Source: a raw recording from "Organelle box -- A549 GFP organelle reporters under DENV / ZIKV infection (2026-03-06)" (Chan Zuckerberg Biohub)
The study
Live A549 human lung adenocarcinoma cells, each well carrying one GFP organelle marker, were imaged in 3D every 6 h on a spinning-disk confocal in two uninfected wells, a Dengue-infected well and a Zika-infected well. For this marker there are 9 Dengue, 8 Zika and 17 control fields.

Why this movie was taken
It is one field of the Zika well (D6) in a systematic collection and was not chosen for what it shows. Left: GFP-tagged PEX3, marking peroxisomes, as a maximum projection that may not span the whole cell depth. Right: label-free phase reconstructed from brightfield, one plane of the same field. No channel reports which cells are infected. There are four frames, at 0, 6, 12 and 18 h after the first; filming began an unspecified few hours after virus was added, and the dose is not given. Scale 0.353 µm per pixel, so each panel is roughly 210 µm wide. GFP is shown at gamma 0.7 with fixed contrast and may saturate; bleaching, drift and focus are uncorrected. Cells can move, divide or detach unseen between frames. Fields of one well may overlap and are not independent replicates.

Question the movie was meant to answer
Do the distribution, number or brightness of PEX3-GFP structures, or the cells' shape and density, change over 18 h in a Zika-exposed well, and does any change differ from uninfected wells?

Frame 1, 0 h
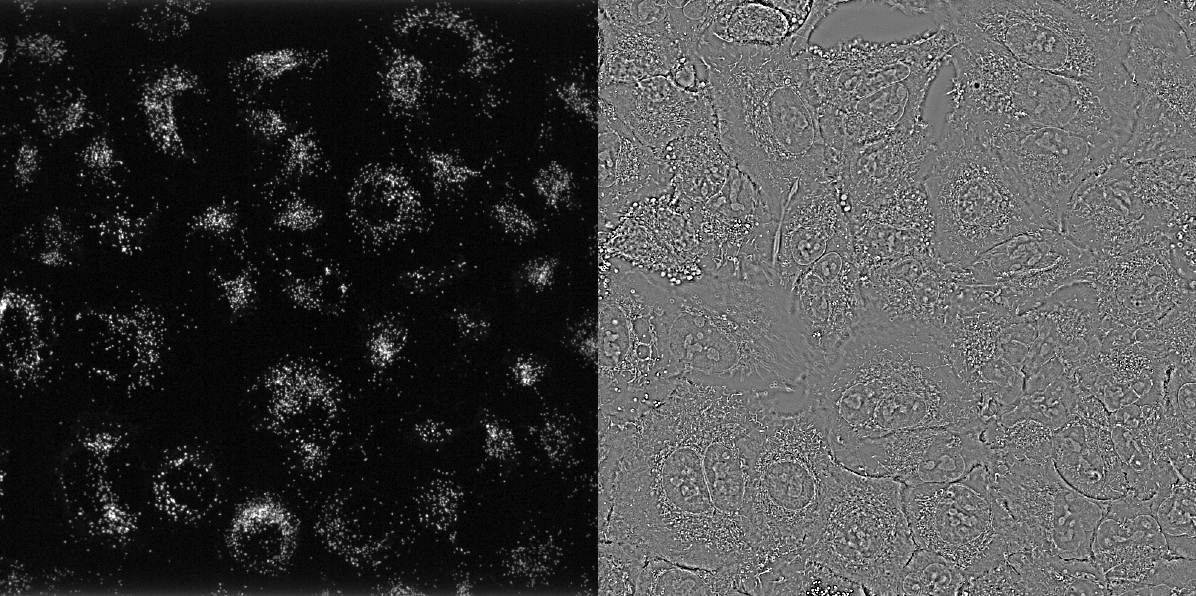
These A549 lung epithelial cells carry GFP on PEX3, a peroxisomal membrane protein that docks PEX19 as it delivers newly made membrane proteins. Peroxisomes oxidise very-long-chain fatty acids, begin ether-lipid synthesis, handle hydrogen peroxide and host some of the cell's MAVS, an antiviral signalling adaptor. Zika remodels ER membranes near the nucleus to replicate. In other work, flavivirus capsid binds PEX19 and infected cells lose peroxisomes, so the experiment asks whether this population shrinks, clusters or dims as infection proceeds.

At this point the peroxisome population looks largely intact: many cells hold dozens to hundreds of separate puncta with little cytosolic haze, so most detectable PEX3 sits in organelles. The puncta surround the nucleus in some cells and gather into compact patches beside it in others, probably reflecting microtubule organisation and cell thickness. Cells differ in abundance and brightness, which uneven reporter expression could explain as readily as infection.

The monolayer is nearly confluent, with flat cells, clear nuclei and nucleoli, and a few gaps. One coarsely granular, contracted-looking area near the left edge may be stressed cells, but nothing identifies it as infected. Since virus was added hours ago, this is a reference point rather than a preinfection baseline.

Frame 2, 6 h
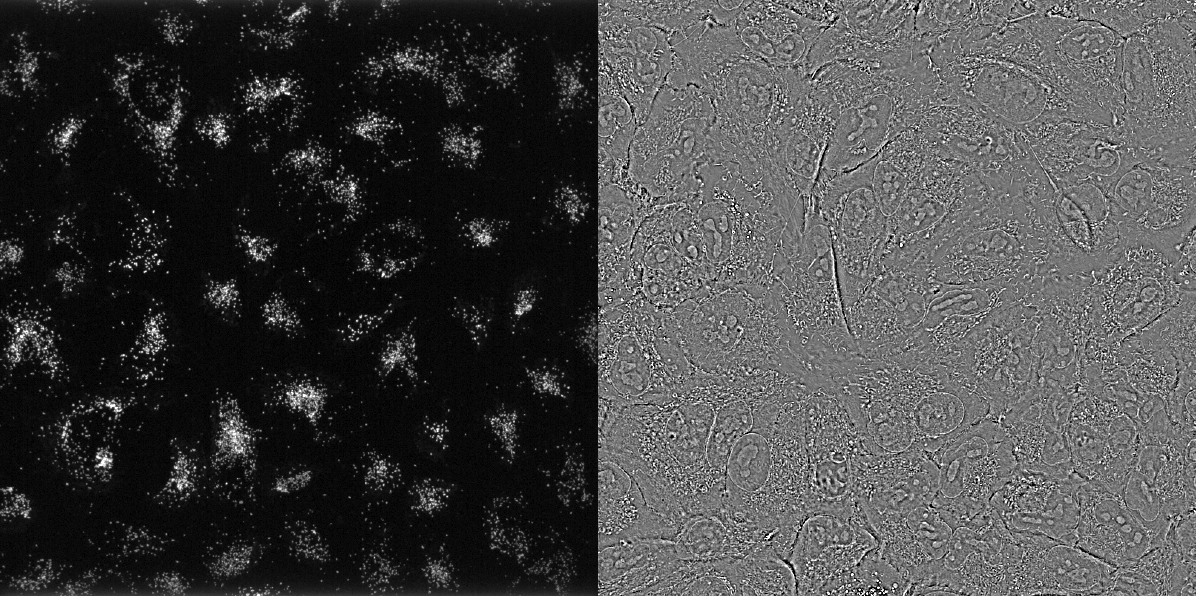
The cells keep a substantial peroxisome population, but many now hold it closer to the nucleus. PEX3-GFP remains in discrete puncta with little cytosolic haze, so there is no sign of widespread peroxisome loss. Open rings and broad crescents are fewer and compact patches beside the nucleus more common: the radius holding half of a patch's signal falls from a median of about 4.8 to 4.2 µm. Dynein-driven transport toward the centrosome could produce this, as could cells narrowing as they crowd. Zika's remodelling of perinuclear ER is possible too, but untested here.

A few distinctive cells can probably be followed. A large binucleate cell at lower left still holds peroxisomes at both ends of the cleft between its nuclei, but one group is now a tight cluster, while a large-nucleus cell at upper right keeps its crescent. Peroxisomes therefore gather in some cells and not others. Most cells cannot be matched with confidence, so part of the overall shift may be a change in which cells are in view.

The monolayer has tightened: cells have filled the gaps near the top, by spreading, migration or division. Flat cells with clear nuclei now occupy the formerly granular left-hand area, so that patch shows no spreading damage, though its original cells may have recovered, moved or detached.

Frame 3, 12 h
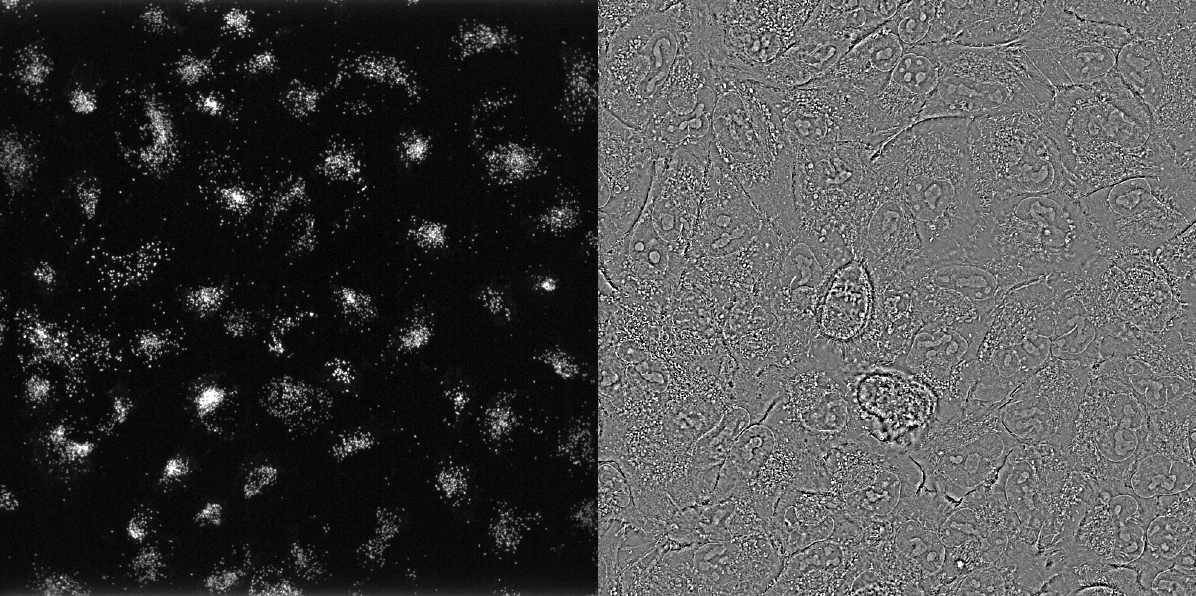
The cells gather their peroxisomes more tightly beside the nucleus. PEX3-GFP is still punctate with little haze, so there is no widespread loss or release of the marker, but the median half-signal radius has shrunk to about 3.6 µm and cores above one fixed brightness rise from 6 to 17. Some are too bright to resolve or count. A few cells keep broad crescents, so the response is not uniform.

Many nuclei are now notched, kidney-shaped or crescent-shaped, roughly ten by eye against only a few at 6 h, and in several the peroxisome patch lies in the hollow. In Zika-infected glial cells, ER gathered into a replication compartment beside the nucleus bends it into a similar bean shape (PMC8699624), so infection is a plausible cause. Crowding or an enlarged centrosomal region could do the same, and no infection marker decides between them.

Two cells near the centre have contracted. The upper, tapered one has a row of short rods across its body, probably chromosomes near metaphase, and its dim puncta lie mainly to one side of that row. The lower one is rounded and coarsely textured, with a rough edge and dim puncta scattered across the cell body; mitotic rounding or early death could each explain it. Their neighbours remain flat and closely packed, so there is no spreading cytopathic damage.

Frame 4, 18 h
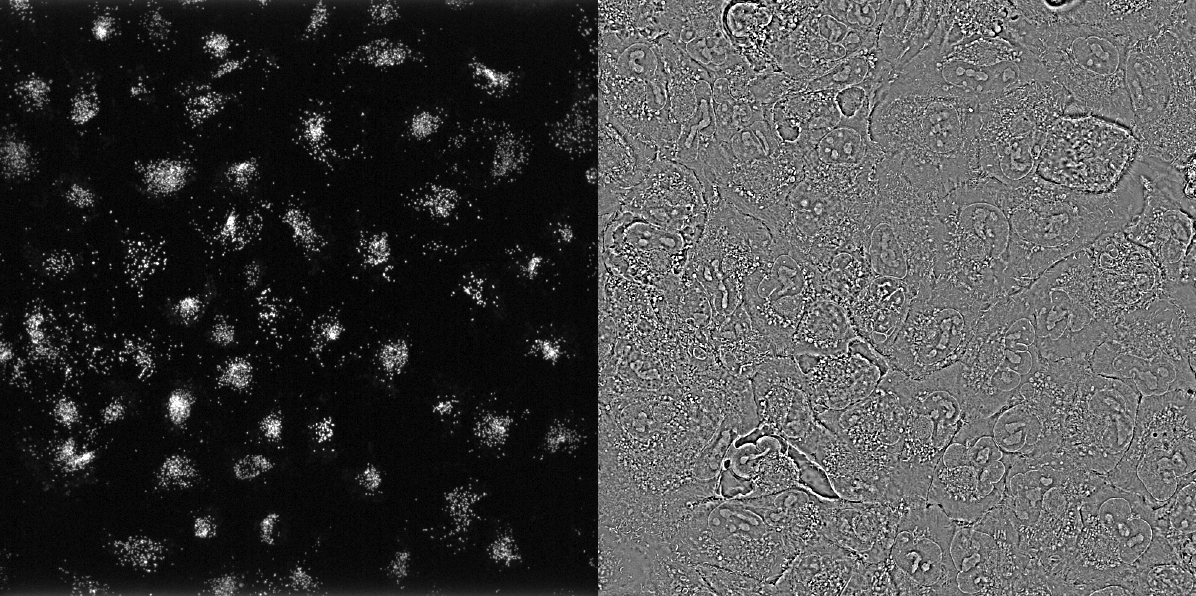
The cells end the series with an abundant and still tightly gathered peroxisome population. PEX3-GFP remains punctate with little haze, and its total in the field stays within about 2% of the 12 h value, so any infection here has not caused widespread loss. Gathering has levelled off rather than reversed: the median half-signal radius stays near 3.6 µm and there are still 17 cores above the same fixed brightness, though the very brightest are slightly less intense.

Nuclear deformation is now conspicuous. A dozen or more nuclei are notched, horseshoe-shaped or divided into lobes, most clearly at lower right, and many curve around a granular juxtanuclear area that holds the peroxisomes. This fits a mass of organelles pressing on the nucleus at the centrosome. A Zika replication compartment could be that mass, but neither viral protein nor ER is labelled, and crowding remains possible.

The two contracted cells near the centre are no longer recognisable. Crowded cells occupy the area, some coarse, with narrow gaps or pockets between them; the earlier cells may have divided, moved or detached. A thickened cell at upper right has coarse, rod-like material in the middle and dim puncta excluded from it, probably an early mitosis. An angular cell at lower left has drawn away from its neighbours and has a nucleus curved around its peroxisomes, suggesting retraction or stress.

Most of the monolayer remains attached and crowded, without widespread cytopathic damage. Attributing the clustering or nuclear shape to Zika would require uninfected controls matched for density and an infection marker.

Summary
Peroxisomes are small oxidative organelles that exchange lipids with the ER and move along microtubules by kinesin and dynein (PMC5888202). PEX3 sits in their membrane and helps insert other membrane proteins, so PEX3-GFP reports where the organelles are rather than how well they work. At 0 h, some A549 cells spread their peroxisomes in rings or broad crescents around the nucleus, while others held compact patches beside it. By 6 h the cells had closed the gaps in the monolayer and compact patches were more common. By 12 h dense cores were common, and this state held at 18 h. Over the same period many nuclei became notched, curved or lobed, often around the peroxisome patch. Two cells contracted near the centre at 12 h, one probably in metaphase, and others thickened or retracted at 18 h. The marker stayed punctate throughout, so the cells kept an abundant population. Crowding, with more centrosome-directed transport, explains some of the gathering. A Zika replication compartment beside the nucleus could add to it, but nothing here reports infection.

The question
Peroxisome distribution changes. The median radius holding half of a patch's signal falls from about 4.8 µm at 0 h to 4.2 µm at 6 h and 3.6 µm at 12 and 18 h. A second field of the same well falls from about 4.9 to 4.1 µm. Among four uninfected fields, two fall by about 16% and two rise slightly, all ending at 4.2 to 5.2 µm, so the gathering looks stronger here. Those fields hold fewer cells and begin with 22 to 36% bare substrate, so density is not matched and infection cannot be separated from crowding.

Number per cell is unresolved because clustered puncta overlap. Brightness gives no sign of depletion: total signal rises about 13% here and 20 to 34% in the uninfected fields, where cells are still filling space, while signal per patch rises or holds in all. In other work, Zika-infected astrocytes lose 60 to 70% of their peroxisomes by 48 h (PMC6678468), so these images may be too early.

The monolayer becomes more crowded and nuclei deform progressively, without general cytopathic damage. Contracted cells also occur in uninfected fields.

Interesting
1. Some contracted cells carry dim, dispersed puncta. At 12 h the upper one has a chromosome-like plate, and at 18 h the upper-right one has central rods that exclude peroxisomes, so both are probably mitotic; an uninfected field shows a similar plate. The lower cell at 12 h could be mitotic or dying. Imaging every few minutes with a chromatin marker and a death dye would separate these.

2. Some cells hold sparse, coarse puncta while neighbours pack many fine ones; one such group left of centre appears in all four frames, possibly the same cell. This could reflect differences in peroxisome fission or reporter expression. Confidence is moderate for the difference, low for identity. Tracking, endogenous PMP70 staining and DRP1 or PEX11β perturbation would test it.

3. Notched or lobed nuclei rise, by eye, from one or two at 0 h to a dozen or more at 18 h, and many cup the peroxisome patch. In Zika-infected glial cells, a replication compartment that often forms a ring of ER beside the nucleus bends it into a bean shape by 24 h (PMC8699624), and in infected A549 cells replication vesicles gather on one side of the nucleus at the microtubule-organising centre (PMC13288479). Some nuclei in crowded uninfected areas are notched too. Confidence is high for the change, low for its cause. Staining for NS3 or dsRNA, the centrosome and the nuclear envelope, against uninfected cells of matched density, would test whether indentation and clustering track infection.

